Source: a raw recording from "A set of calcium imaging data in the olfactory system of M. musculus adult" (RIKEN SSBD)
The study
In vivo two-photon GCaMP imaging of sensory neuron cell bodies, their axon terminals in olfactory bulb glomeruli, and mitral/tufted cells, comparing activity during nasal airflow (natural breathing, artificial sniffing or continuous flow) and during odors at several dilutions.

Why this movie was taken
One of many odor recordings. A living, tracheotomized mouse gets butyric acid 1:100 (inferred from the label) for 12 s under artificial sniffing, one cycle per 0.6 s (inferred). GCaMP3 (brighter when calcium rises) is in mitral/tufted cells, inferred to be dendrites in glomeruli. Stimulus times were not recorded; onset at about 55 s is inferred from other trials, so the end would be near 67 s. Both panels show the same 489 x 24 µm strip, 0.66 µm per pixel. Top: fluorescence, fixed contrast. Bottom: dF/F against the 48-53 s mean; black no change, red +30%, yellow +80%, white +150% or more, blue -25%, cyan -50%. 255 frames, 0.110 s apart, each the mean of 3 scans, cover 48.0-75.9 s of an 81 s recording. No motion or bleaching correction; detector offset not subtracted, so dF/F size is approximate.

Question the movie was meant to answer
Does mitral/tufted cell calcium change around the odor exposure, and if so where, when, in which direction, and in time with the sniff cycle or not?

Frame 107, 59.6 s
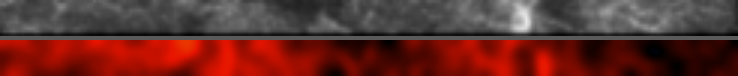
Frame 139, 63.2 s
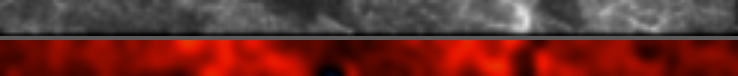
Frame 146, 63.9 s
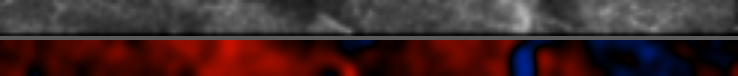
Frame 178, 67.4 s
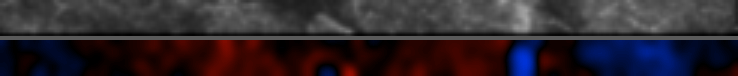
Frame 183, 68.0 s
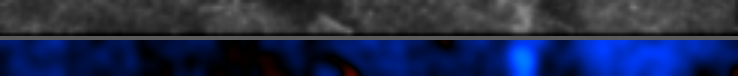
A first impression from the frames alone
Tissue displacement probably begins during the odor response (about 60 s), not after it, and may be stimulus-coupled. Seen: from about 60.7 s the wedge gains signal at its tip and loses it near its base, and this paired pattern persists to 75.9 s. Over about the same interval (59.6-62.3 s) the cell body changes from a full bright rim to an arc on one side. My notes placed the displacement only at 69.2 s, so the cell body's fall below baseline from about 61 s starts together with a small shift. Inference: odor-driven vessel dilation can follow neural activation by seconds, and could push tissue sideways or in depth or add blood absorption. Slow drift or a movement of the animal is an alternative. This weakens the reading of cell-body inhibition.

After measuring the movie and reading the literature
Bulb tissue slides under a micrometre during odor
In four of four odor recordings of one strip of a mouse's olfactory bulb, the tissue slides slowly sideways by about half a micrometre while the odor is probably on and partly slides back afterwards, but without an odor-free recording the odor cannot be shown to cause it, and the slide is too small to explain why a bright cell dims.

The first reader saw a wedge beside a gap between glomeruli gain signal at its tip and lose it at its base from about 60 s, and proposed that tissue moves during the odor. Motion is there. In four of four recordings of this field the wedge shifts by 0.55-1.1 um, depending on method, reaching half by 59.3-62.4 s. It is a ramp, and the tip's first brightening, at 55.7 s, is partly calcium response.

What the claim of odor coupling needs is an odor-free recording, and there is none. Part of the evidence goes against it: in two of four trials the wedge's own pre-odor trend, extended, predicts its position late in the odor, and fitted ramp starts in the same two precede the odor. The better evidence is a second motion that the reader did not list. The whole strip slides left by 0.28-0.46 um at 65-67 s, in 51 of 52 local windows over four trials, from near zero just before the odor, and partly returns in four of four. I put odor coupling at 0.65 for this slide and 0.5 for the wedge.

Could processing make it? Frames average three scans, are smoothed and enlarged 3x, and the strip has about 12 recorded lines, so sizes are sub-pixel and uncertain. Averaging cannot create a slow ramp, and the wedge shift survives binning to recorded pixel size. Brightness change can imitate motion: motion-free frames give up to 0.47 px in one trial, but 0.2 px or less with the response fitted, against about 1.5 px. Rising and falling edges both move left, though unequally, so some bias remains. The excerpt begins at 48 s, which leaves a short pre-odor trend.

The cause is untested. Tissue displacement with arteriole dilation is known in cortex (PMC7441569, opened). Here no vessel is labelled, and the two sides of the gap move together during odor, which speaks against a vessel opening in the gap. Drift, animal reaction, swelling and depth motion remain.

The reader's suggestion that motion weakens the cell-body decrease does not hold for in-plane motion after the odor: a shift of that size predicts 5% or less, against 40-47% dimming in four of four. Late in the odor the main movie's cell falls 18% against 0.1% predicted, but in F4 6% is observed and 5% predicted. In F5 the wedge has moved while the cell is not dim. Depth motion or blood absorption could still contribute, and dimming need not be inhibition.

What is left as new is a setting: one field, one animal, one odor, four recordings.

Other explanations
1. Slow drift unrelated to odor. For: negative wedge slopes before odor in 4 of 4 (48-55.5 s, -0.036 to -0.089 px/s); trend alone explains the wedge at 64-67 s in 2 of 4; field offsets of 3-6.5 px between trials. Against: strip slide starts from near zero and partly reverses in 4 of 4; wedge plateaus. Likelihood 0.3 for the strip, 0.5 for the wedge.

2. Brightness change read as motion. For: null up to 0.47 px in one trial; rising and falling edges differ in size. Against: nulls with two activity patterns mostly far smaller, both edge signs move the same way, injections recovered. About 0.1.

3. Animal or breathing reaction. For: F3 jumps up to 5 px in its last frames. Against: ramp of about 10 s. About 0.15.

4. Activity-linked swelling or fluid shift: same timing, not separable from vessel dilation. About 0.1.

5. Depth motion of an oblique fibre. Wedge sharpness rises in F3, not in F4 or F5. Not excluded for the wedge.

6. Gap widening by a vessel. At 65-67 s windows left and right of the gap move alike (-0.51/-0.44, -0.65/-0.69, -0.70/-0.68, -0.80/-0.73 px), so no widening is seen during odor; later the right side has returned more in 4 of 4. This is evidence against a vessel opening within the gap itself.

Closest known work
PMC7441569 (opened), nearest: two-photon imaging in awake mouse somatosensory cortex (21 vessels, 7 mice) shows tissue displaced as arterioles dilate in locomotion, by 20-80% of wall displacement; simulated up to 1.2 um for 1.8 um dilation. Same: slow micrometre-scale tissue displacement around an activity-linked event. Differs: cortex, labelled vessels, radial motion. Left as new: only the setting, i.e. bulb strip, odor trials, 4 recordings of one field; the vascular link is not shown here.

PMC12119086 (opened): GFP controls in mouse cortex; fluorescence changes correlate with vessel dilation. Detectable brain motion at locomotion onset but not with visual stimuli, which speaks against assuming sensory-driven motion.

PMC7318612 (abstract only): z-motion correction in behaving mice.

PMC9780254 (abstract only): arteriole dilation has early and late parts in sustained stimulation; compatible timing only.

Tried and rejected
Step at 60 s: not seen; fitted ramp starts scatter (51.8, 57.3, 57.8, 50.8 s), two before the inferred odor onset, so no latency is claimed. Sniff-locked displacement: fluorescence peaks near 1.66 Hz in 4 of 4, the tracked shift shows no consistent peak. Uniform motion: rejected, glomeruli show near-zero or opposite dy during odor. Broad dy step after 67.5 s away from the gap: discarded as probably dimming bias. Late response pattern as dx null (-0.43 to -0.87): invalid because it contains the motion. Saturation: none in the cell before odor or late, but 25-36% of its pixels at 55.7-58 s, so its peak is underestimated; the later drop is unaffected. My first version counted 12 windows; there are 13.

